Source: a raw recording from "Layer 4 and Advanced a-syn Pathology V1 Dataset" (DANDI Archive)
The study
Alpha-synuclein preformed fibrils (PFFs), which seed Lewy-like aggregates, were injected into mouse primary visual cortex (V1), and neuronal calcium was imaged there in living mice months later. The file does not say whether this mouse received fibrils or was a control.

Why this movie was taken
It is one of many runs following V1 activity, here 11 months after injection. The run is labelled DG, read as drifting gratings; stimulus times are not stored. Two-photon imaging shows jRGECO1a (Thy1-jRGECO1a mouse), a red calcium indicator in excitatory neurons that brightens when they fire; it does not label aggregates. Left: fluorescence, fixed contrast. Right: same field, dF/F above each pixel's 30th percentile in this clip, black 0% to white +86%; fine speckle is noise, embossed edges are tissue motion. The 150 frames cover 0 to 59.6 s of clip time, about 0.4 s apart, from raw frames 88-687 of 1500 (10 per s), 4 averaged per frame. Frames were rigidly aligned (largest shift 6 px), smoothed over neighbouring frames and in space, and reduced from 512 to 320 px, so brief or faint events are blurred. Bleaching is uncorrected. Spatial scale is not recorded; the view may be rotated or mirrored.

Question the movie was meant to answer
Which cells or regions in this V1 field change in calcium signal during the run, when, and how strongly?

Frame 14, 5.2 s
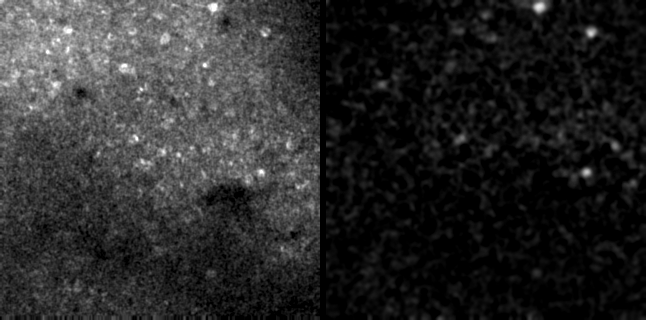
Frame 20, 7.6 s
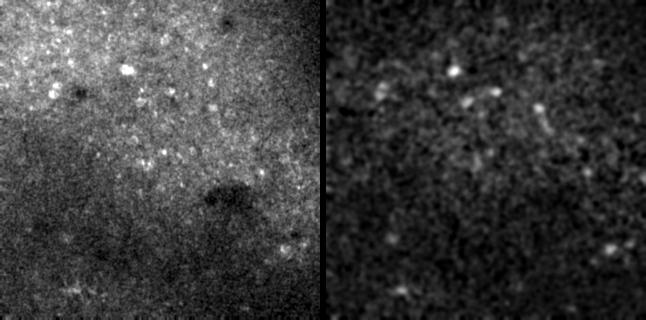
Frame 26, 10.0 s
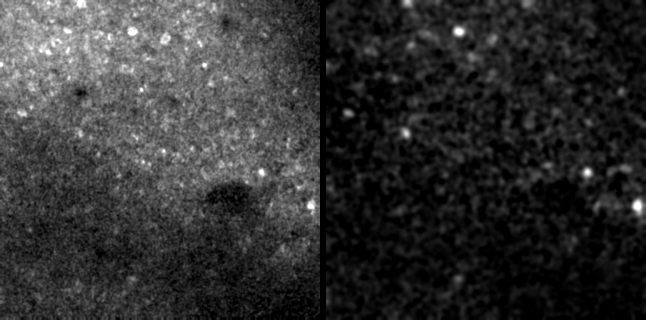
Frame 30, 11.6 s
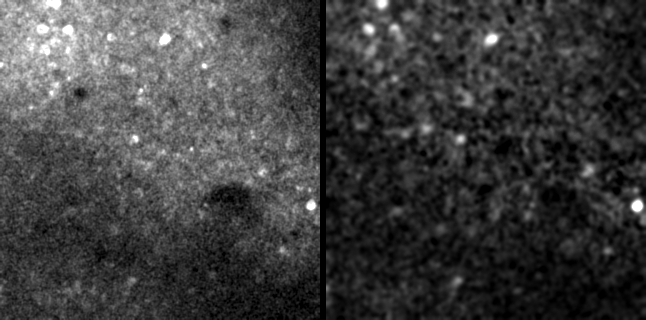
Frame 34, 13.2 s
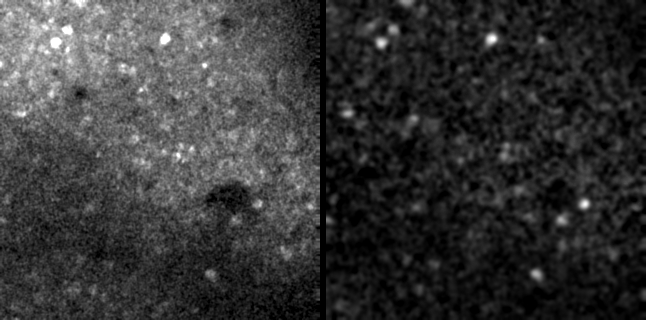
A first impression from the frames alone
A late-firing margin neuron returns about every 16 s, in every fourth population response. Seen: this site is bright at about 4.4-5.2, 20.4 and 36.4-37.2 s, and a site cut off by the same margin is bright at 52.4-53.2 s. Each time it is at or after the neuropil crest and tends to outlast it. It is not evident in the intervening cycles shown. The notes treat these as separate events. Established: V1 pyramidal cells are tuned to orientation and direction. Inference: if gratings are shown in a fixed order, a cell returning every fourth 4 s cycle would be reporting its preferred stimulus, or the same orientation drifting both ways in an eight-direction set. The hidden stimulus order might then be recoverable from the cells. Caveat: there are only four recurrences, and the last is clipped by the margin during brain displacement.

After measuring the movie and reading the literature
One edge neuron's biggest responses come 16 seconds apart
One neuron at the edge of the imaged mouse visual cortex gives its four biggest calcium flashes about 16 seconds apart, but it also fires off that schedule, and neither its neighbours as a group nor five other recordings show a 16-second repeat, so chance spacing of ordinary responses cannot be told from a hidden stimulus order.

The test that would decide this, the full 1500-frame trace against the stimulus log, could not be run. What follows concerns one cell of 62 ROIs in one 60 s excerpt.

The cell is real. A neuron at the upper edge, with visible soma and processes, brightens strongly four times. With neuropil subtracted, the peaks are at 4.8, 20.4, 36.8 and 52.8 s, dF/F 0.46-0.76, spaced 15.8-16.1 s. The first three fall in stable frames. The fourth coincides with a shifted, padded image, so identity is probable but size unreliable.

The description needs two corrections. The cell is not silent in between: at 24.0 s it shows a response of dF/F 0.31-0.37, robust to ROI size and neuropil factor, with smaller rises near 1.6, 8.8, 16.4 and 44 s. And although it peaks 0.4-0.7 s after the field crest in the big events, that is within the ordinary range of other cells, and at 24 s it peaks with the crest.

The field pulses every 4 s here and in all five other movies: two other runs of this mouse and three other mice. A trial clock is the natural inference; stimulus times are not stored.

If every fourth trial repeated a stimulus, other tuned cells should repeat too. As a group they do not: lag-four p=0.29-0.36, and 0 of 5 other movies show it. Injected fixed orders are found if about 40% of cells follow them, less well if fewer do; for an eight-condition order the test is weak.

Some measurements lean the other way. For this cell alone the four-cycle pattern has p about 0.002-0.003 and, allowing for choosing it among 62 ROIs, 0.09-0.17: borderline. Without the clipped event it is still p=0.013 alone. Cycles 1, 5 and 9 are more alike across other cells than 91% of triplets, though adding cycle 13 removes this, and crest size has a non-significant lag-four correlation of 0.27. One other movie shows an eight-cycle repeat.

I favour an ordinary, probably selective V1 neuron whose strongest responses fell evenly by chance or in a non-periodic sequence (about 65%), with a fixed stimulus order at about 25%. Averaging cannot create the spacing, but a short excerpt with four recurrences can mislead. Cells answering two opposite grating directions are known (PMC4040453), and Thy1-jRGECO1a grating responses are published (PMC6181368), so nothing biological is left as new. Searches found no paper on this dataset. Nothing here bears on alpha-synuclein: treatment is unknown.

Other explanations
1) Eight-condition fixed order (32 s), cell answering both directions of one orientation. About 18%. For: spacing; such cells are published (PMC4040453); triplet 1-5-9 similarity 0.093. Against: 24 s event; lag-8 population p=0.62, but power is weak. Not excluded.
2) Four-condition fixed order (16 s). About 7%. Against: lag-4 population p=0.29-0.36, 0 of 5 other movies, 24 s event. A sparse code in under 20-40% of cells could escape the test.
3) Intrinsic slow rhythm or cycle-skipping adaptation. About 5%. Untested; four intervals' worth of data at most.
4) Motion, focus, edge padding. About 2% for events 1-3 (residual shift 0.4 px or less, soma shape). The fourth event's size is compromised.
5) Behavioural state (running, arousal) driving some events: about 3%; not recorded.
Fibril-driven activity: untestable, treatment unknown.

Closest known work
Nearest: PMC4040453 (opened in passages): mouse V1, 8 directions x 10 repeats; example neuron answers only 315 and 135 degrees. Same: selective, variable grating responses in V1. Differs: stimulus known, OGB dye, anaesthetised, no fibrils. Left as new: nothing biological; only the possibility of recovering an unstored stimulus order.
PMC6181368 (opened in passages): Thy1-jRGECO1a V1 responses to 8 directions, 75th-percentile dF/F 95%. Differs: stimulus known, no fibrils.
PMC6191427 (opened in passages): stable orientation tuning, random order. Differs: GCaMP6f, 250 ms static gratings.
PMC8643497 (opened in passages): raised activity in somatosensory cortex 9 months after striatal fibrils; not evidence here.

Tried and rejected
- Bonferroni (0.56) was too harsh; permutation family-wise p is 0.09-0.17, so the earlier confidence in chance was lowered.
- Same cell in other runs of mouse 1215: registration with rotation +/-20 degrees and mirror failed.
- A 40 s repeat in main (lag-10 p=0.001-0.002): carried by cycles near 12-14 and 52-54 s, when image similarity fell to about 0.72-0.74. With displaced cycles removed one pair remains, r=0.001. Not repeated at p<0.05 in the other runs.
- Other movies' lag peaks differ: 3 and 6 (mouse 1214), 5 and 8 (1125), 3 and 5 (1215, 12 months). Uncorrected. They show that cycle patterns can recur, which neither proves nor excludes fixed orders that differ by run.
- Evenly spaced top-four cycles (3 or 4 apart) in other ROIs: 3 of 127 in mouse 1226, 0 in the other four movies.
- Excerpting and averaging: 4-frame averaging and 1-2-1 smoothing (0.4 s) blur timing but cannot create 16 s spacing. The 60 s excerpt of 150 s could: it shows only four recurrences. Padding affects event four; saturation caps event size.

